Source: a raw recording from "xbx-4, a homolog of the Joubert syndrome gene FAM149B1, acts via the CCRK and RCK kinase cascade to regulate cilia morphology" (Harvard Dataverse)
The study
XBX-4 is the worm homolog of the Joubert syndrome protein FAM149B1. The authors filmed GFP-tagged XBX-4 in sensory cilia of live wild-type worms and dyf-18 mutants (DYF-18 is the worm's CCRK kinase), made kymographs and measured particle velocities.

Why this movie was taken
It is one of many recordings of amphid, phasmid and AWA cilia collected for that analysis. All deposited recordings are included, among them ones filed as not moving or discarded, so particle movement should not be assumed. This one shows the head of a dyf-18 mutant, imaged at the amphid cilia. Grey is XBX-4::GFP, expressed from the xbx-4 promoter (promoter and tag order inferred from the file name); dendrites and tissue autofluorescence may also appear. Single plane, one channel, 0.133 µm per pixel (field about 68 µm wide), 318 frames 0.302 s apart, 0 to 95.8 s; each frame averages three raw frames. Contrast is fixed with gamma 0.5, so bright spots may clip; there is no bleach correction. The stack was probably motion-aligned, so shifting black edges and whole-image jumps or rotations may be artefacts. No stimulus is recorded; age, immobilisation and orientation are unknown.

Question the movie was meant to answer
Where is XBX-4::GFP in the amphid cilia of a dyf-18 mutant, and does any of it move along them?

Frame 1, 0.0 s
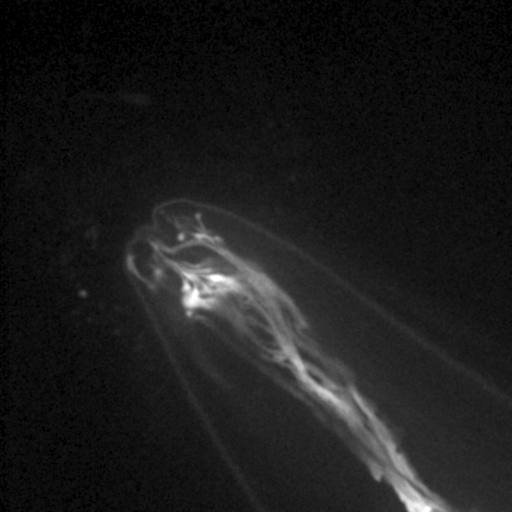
The amphid is the worm's main paired chemosensory organ: twelve neurons on each side send dendrites to the nose, where most end in slender cilia that share a channel open to the outside and a few, such as AWA, end in elaborate cilia embedded in the sheath glia. In other work, kinesin-II and OSM-3 carry IFT trains to the ciliary tips and dynein brings them back at roughly a micrometre per second, while the kinases DYF-18/CCRK and DYF-5/MAK restrain ciliary length and tune motor behaviour. The experiment asks whether XBX-4, a Joubert syndrome protein homolog, still enters cilia and travels along them without DYF-18.

In this mutant, XBX-4::GFP is abundant in the sensory endings near the nose and in the processes behind them. It is very strong in a tangled patch a few micrometres behind the lips, probably ciliary bases or crowded, misshapen cilia, with thin strands reaching forward. It is about as strong again where the bundle leaves the view toward the rear. The long bundle running tens of micrometres back is too long to be channel cilia, so it is probably mainly dendrites, perhaps with tissue autofluorescence. The dim body outline is probably cuticle. Signal is mostly continuous rather than punctate, and one frame cannot show whether any of it moves.

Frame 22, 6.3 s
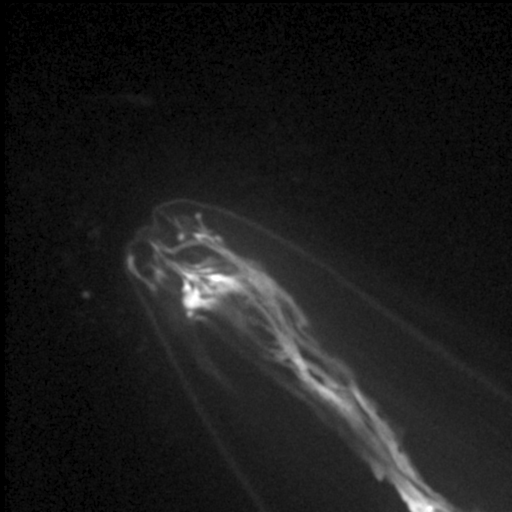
The sensory endings hold their XBX-4::GFP in an essentially unchanged pattern over these six seconds. The bright patch behind the lips, the thin strands reaching forward and the branching bundle behind all keep their shape and relative brightness, and no discrete particle can be followed along any of them. At about a micrometre per second, as in other IFT work, a train could cover most of a channel cilium in this time, so a stable average pattern does not exclude transport. Dim trains could be hidden by a larger pool that is soluble, membrane-bound or held at ciliary bases, and frames about a second apart could miss them.

Some fainter strands in the bundle sharpen or fade slightly, probably because the head tilts or shifts through the focal plane rather than because protein redistributes. The interval therefore shows that a large XBX-4 pool persists without DYF-18, but leaves its movement unresolved.

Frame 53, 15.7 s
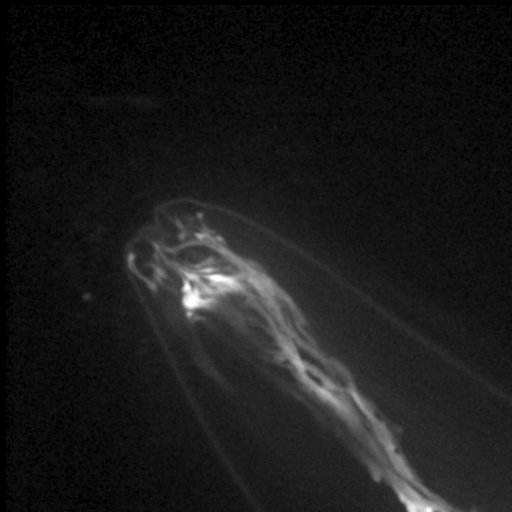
The sensory endings and their dendrites come into view at a different depth early in this interval, with nothing to show XBX-4::GFP being moved between them. Between about 6.3 and 6.9 s everything changes at once. Midway along the bundle a strand's rounded bow and the narrow gap beside it become well defined, the faint separate process behind the patch gains about half again in contrast, and the short strands of the bright patch merge into a rounder mass, while the rear of the bundle dims. A change completed within about 0.6 s over tens of micrometres is far faster than IFT at roughly a micrometre per second, so it is a focal step, by the head or the microscope, and not transport.

The new view then holds. Around 13 s a spot at the tip of an arched ending in one lip fades by about a fifth and begins to recover within a few seconds, probably because that lip tilts slightly out of focus. No particle can be followed along the strands. The persistent pattern fits a large standing pool, but does not show whether its molecules are immobile or exchanging.

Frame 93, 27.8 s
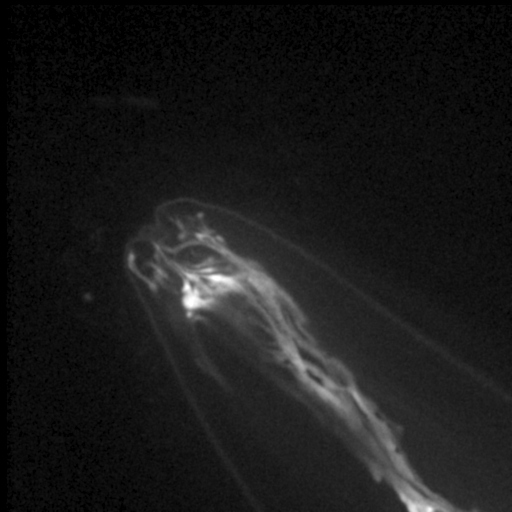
The sensory endings and dendrites hold their XBX-4::GFP distribution for another twelve seconds, with no compartment visibly gaining protein. The bright patch behind the lips, the strands reaching toward the nose and the bowed strand midway along the bundle all persist. That bow has now kept its shape for about twenty seconds, so it is a stable feature of the process rather than cargo passing through.

The change here is mechanical: from about 16.6 s the rear of the bundle sits roughly 0.3 µm to one side, then returns by about 26 s, while the nose stays nearly fixed. A slight head swing or imperfect alignment would do this.

No individual particle can be followed. Along the thin strand that converges from the patch onto the lips, a brightness ripple of only a few per cent seems to drift noseward at about 0.5 µm/s. It lies at the limit of noise and coincides with the head swing, so it is a hint at most. A steady pool could be anchored, or could be exchanging with entry and exit in balance. XBX-4 clearly remains concentrated near the endings without DYF-18, but its transport is still unresolved.

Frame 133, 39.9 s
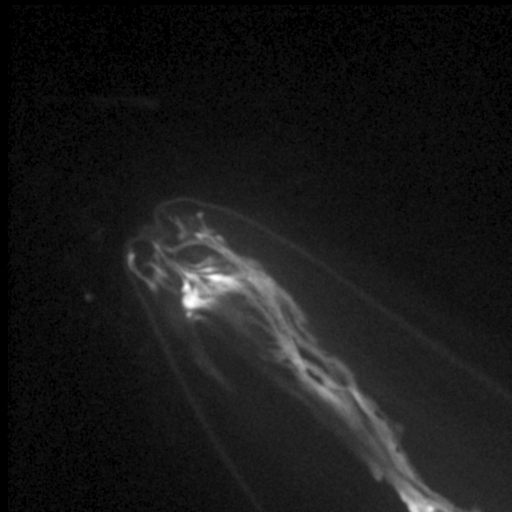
The sensory endings and dendrites show no visible redistribution of XBX-4::GFP over these twelve seconds. The protein stays concentrated in the bright patch behind the lips, with the same strands reaching toward the nose and the same open bow midway along the bundle. The fine process closing the back of that bow looks a little crisper, probably through a slight focus change, since it neither travels nor lengthens.

The distribution has now held for about 40 s, several times longer than a train moving at typical IFT speed would need to run the length of a channel cilium. Large net accumulation or clearance on that timescale is therefore unlikely, although balanced traffic in both directions would look the same. Any slight overall dimming would more simply reflect bleaching than protein loss. No moving particle can be identified at these two-second steps, so whether XBX-4 travels without DYF-18 remains open.

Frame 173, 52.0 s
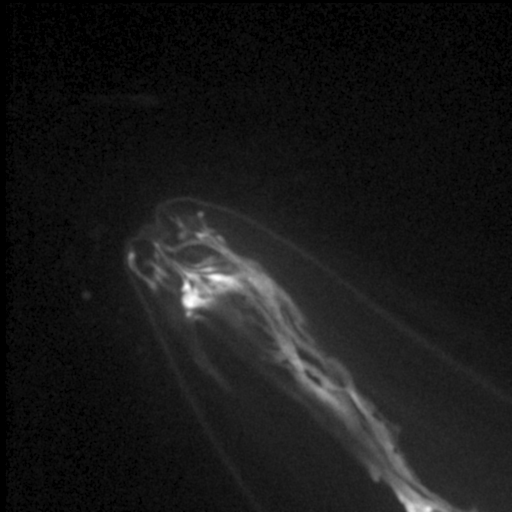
The sensory endings keep XBX-4::GFP where it was, and no strand lastingly gains or loses protein relative to its neighbours over these twelve seconds. The bright patch behind the lips, the fine strands reaching toward the nose and the bowed process midway along the bundle all persist, now for more than half the recording.

The small changes are mechanical. From about 47 s the body outline and the rear of the dendrite bundle swing together by roughly 0.3 µm while the patch stays nearly fixed. At the same moment two spots at the ends of an arched ending in one lip fade together, the outer one by about a third, and largely recover by 52 s, although the arc between them hardly changes. Paired fading timed with the swing points to the lip tilting through the focal plane, rather than XBX-4 leaving and returning. The bow's rim and the narrow gap beside it also vary a little in sharpness, which fits the same tilt.

No particle can be followed. The pattern strengthens the case for a standing XBX-4 pool that persists for nearly a minute without DYF-18, but whether a smaller, mobile fraction rides IFT remains unresolved.

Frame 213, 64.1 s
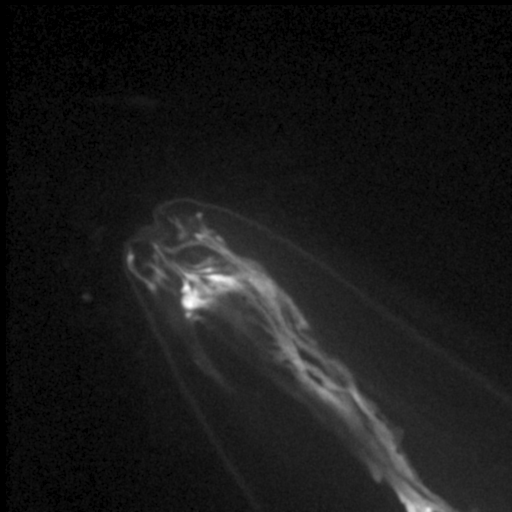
The sensory endings still hold XBX-4::GFP in the same pattern, while the dendrite bundle behind them shifts slightly in a way that looks mechanical. From about 58 s, a short process along the bundle's outer edge sharpens into a small hook with a blunt end and stays that way. It appears within about a second, as that stretch of bundle jumps sideways by roughly 0.1 to 0.2 µm, and the nearby bow looks flatter as it does so. One process gaining definition in step with movement of its neighbours fits a slight roll or tilt of the head, bringing different depths into focus. Local bending is possible, but outgrowth or arriving cargo is less likely because the hook's outline was already faintly present and no particle is seen approaching it.

The bright patch behind the lips and the strands ahead of it do not visibly gain or lose protein relative to each other, and no train can be followed. The pool persists without DYF-18, but only a wild-type comparison could show whether its size or placement is normal.

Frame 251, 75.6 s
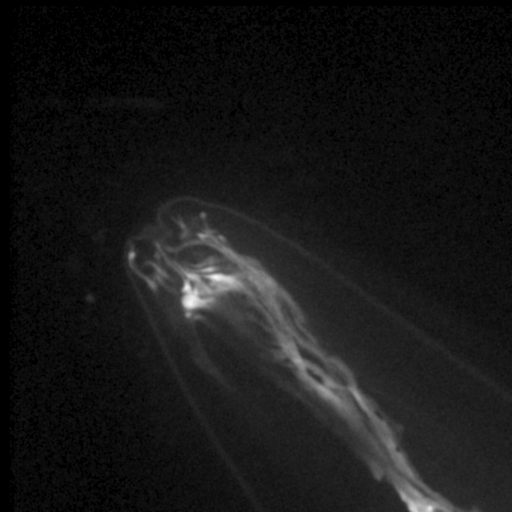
The sensory endings still keep XBX-4::GFP in place, and the dendrite bundle now largely reverses its recent change. The small hook along the bundle's outer edge fades gradually from about 65 s, and by about 72 s its blunt end has blended back into the neighbouring strands. The bow behind it is again rounder and more clearly rimmed by the end. This reversible change favours a slight roll or tilt of the head through the focal plane, and weakens outgrowth or arriving cargo as explanations for the hook.

One lip changes more abruptly. The spot at the tip of its arched ending loses about a third of its brightness within a second at about 71 s, then returns brighter and crisper than before by 75 s, as the lip shifts by about 0.2 µm. A second spot in the same ending dims with it, and nothing travels along the arc between them, so the lip probably tilted out of focus and back. The bright patch behind the lips neither spreads nor empties, and no particle can be followed. The standing pool has thus lasted about 75 s without DYF-18, with transport still unresolved.

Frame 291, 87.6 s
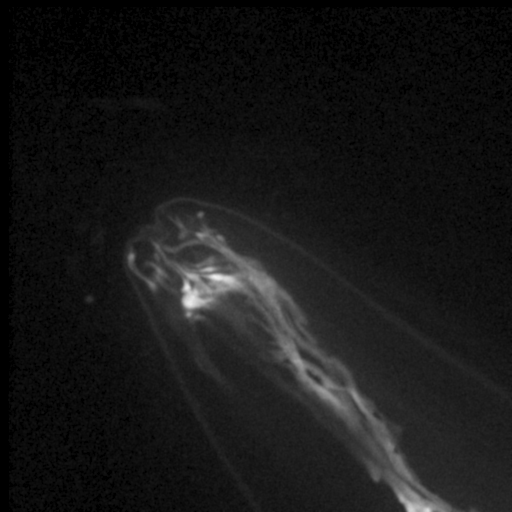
The sensory endings keep XBX-4::GFP in the same places for another twelve seconds. The bright patch behind the lips neither spreads nor empties, and no particle can be followed along the strands.

What changes is again probably mechanical. From about 78.5 to 80.5 s the rear of the dendrite bundle and the body outline swing by roughly 0.4 µm, while the bright patch moves much less, and one lip with its fine endings shifts by about 0.2 µm. The two spots in that lip's arched ending are at their brightest around 78 to 82 s, then lose about a quarter of their signal together by 87 s. They change in step with the movement and the arc joining them hardly alters, so a slight tilt through the focal plane explains this better than XBX-4 leaving the ending. Along the bundle, the bow and the outer-edge process vary only slightly in sharpness.

The distribution has held for nearly 90 s without DYF-18, making slow net redistribution on this timescale unlikely. It cannot distinguish anchored XBX-4 from balanced exchange.

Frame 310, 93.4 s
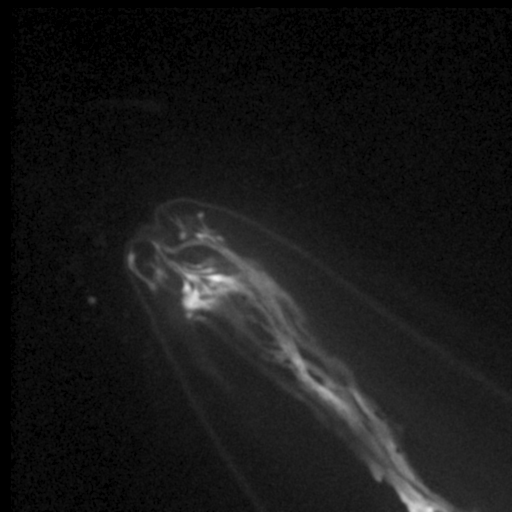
The sensory endings and dendrites pass through two quick changes of depth in this interval, with no sign of XBX-4::GFP being redistributed. Between about 88.5 and 89.4 s the bow's rim, the faint separate process behind the patch and the spots in one lip all become crisper, while the rear of the bundle dims. This view lasts about three seconds. Between about 92.2 and 93.4 s the change reverses and goes further: the bow and the bundle's outer edge soften, strands along the inner edge sharpen and the faint process nearly fades. Each step takes about a second across tens of micrometres and a speck outside the worm sharpens with the second, so focal steps explain them better than transport, perhaps with a slight head roll. The final view closely matches the one at the very start, as expected if the original depth has been regained.

The second step is informative about the bright patch, which now looks less like one mass and more like several short strands and spots. It is therefore probably a cluster of endings or ciliary bases stacked in depth, and its apparent dimming need not mean protein loss. No particle can be followed, so the XBX-4 pool persists without DYF-18, but its transport remains unresolved.

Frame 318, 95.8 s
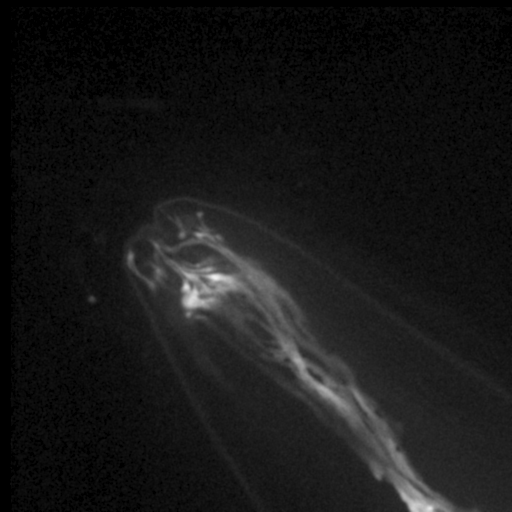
The sensory endings hold XBX-4::GFP in place through the last 2.4 s. The tissue stays at the depth it reached by 93.4 s, with the patch behind the lips still resolved into short strands and spots, so that change was a lasting focal step rather than a transient burst of protein movement.

The moments compared here are only 0.3 to 0.6 s apart, so a train at about a micrometre per second would advance less than a micrometre between them and could be matched along an isolated strand. None is seen. The small spots in the fine endings of one lip also stay put, although such a train would have moved over 2 µm, so they are probably fixed endings or local accumulations rather than moving trains.

Over the whole recording, XBX-4 keeps a stable distribution in endings and dendrites without DYF-18, while every region dims by roughly a quarter to a third, as bleaching would do. Position-time traces along four separable strands show no clear moving train, although several trains each carrying about a tenth of the local signal would have shown. Dimmer trains, or trains hidden among crowded cilia, remain possible.

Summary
Amphid neurons send dendrites to the nose, where their cilia sense chemicals. In other work, IFT motors carry cargo along these cilia at about a micrometre per second, and DYF-18/CCRK helps restrain ciliary length [PMC9391949] and tune motor behaviour. In this dyf-18 mutant, XBX-4::GFP fills a bright cluster of probable ciliary bases or misshapen cilia behind the lips, fine strands reaching forward, and a long bundle that is probably mainly dendrites.

That distribution lasts the full 95.8 s. Every region dims by about a quarter to a third, as bleaching would do, but none fills or empties relative to the others. The changes in detail look mechanical. The focus steps at 6.3–6.9 s, when a bowed process becomes clear and the cluster blurs into a mass. It steps further at about 89 s, and returns at 92.2–93.4 s to a view that closely matches the start. Between these steps the rear of the bundle swings by 0.3–0.4 µm (around 17–26, 47–55 and 79–88 s). A hook sharpens at about 58 s and blends back by 72 s. Spots in one lip fade and recover within seconds near 13, 49 and 71 s, most simply because the lip tilts through the focal plane.

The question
The movie answers the question partly. Location is fairly clear at the level of the tissue: without DYF-18, XBX-4::GFP remains in sensory endings near the nose and in the processes behind them (0.0, 27.8, 52.0, 87.6 and 95.8 s). Crowding and the lack of a ciliary marker prevent me from assigning signal confidently to cilium, base or dendrite tip. Two wild-type recordings from the same collection also show a bright cluster, endings in the lips and a long bundle behind, so these broad features are not peculiar to the mutant.

No clear movement is found. Position-time traces at 0.3 s steps along the strand converging on the lips, a second forward strand and two bundle strands show no distinct train, although several trains each carrying about a tenth of the local signal would have been seen. One faint exception is a noseward ripple of a few per cent at about 0.5 µm/s in the converging strand, around 16–28 s. It is at the noise limit, coincides with a head swing and is absent late in the movie, so I would not call it transport. Strands traced in one of the wild-type recordings showed no convincing trains by the same test either. The lack of visible movement therefore cannot be blamed on the mutation, and dim or hidden transport remains possible.

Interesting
1. XBX-4::GFP extends tens of micrometres behind the endings, brightening toward the rearmost part in view. It could be a soluble or membrane-bound supply pool, overexpression, or overlapping dendrites. A long labelled bundle is also present in wild type, so it need not reflect loss of DYF-18. I am fairly sure of the extent, unsure of the cause. Endogenous tagging, untagged controls and photobleaching of single dendrites would separate these.

2. The bright cluster contains short, uneven strands and spots, best resolved at 0.0 and 95.8 s. Another dyf-18 recording, apparently of the same head at a different depth, shows it as a fan of short strands converging toward the nose. Endings or ciliary bases stacked in depth are therefore the likeliest reading, with moderate confidence. Whether they are normal or deformed is open. Z-stacks with transition-zone and membrane markers, in wild type and mutant, would test this.

3. Fine endings with persistent spots lie in the lips, apart from the main cluster, and their brightness rises and falls with small lip movements. They could be cilia of labial or cephalic neurons, or stable XBX-4 accumulations at their tips or bases. Their persistence is fairly certain, their identity a guess. Cell-specific markers would identify them, and bleaching individual spots would show whether their XBX-4 exchanges.

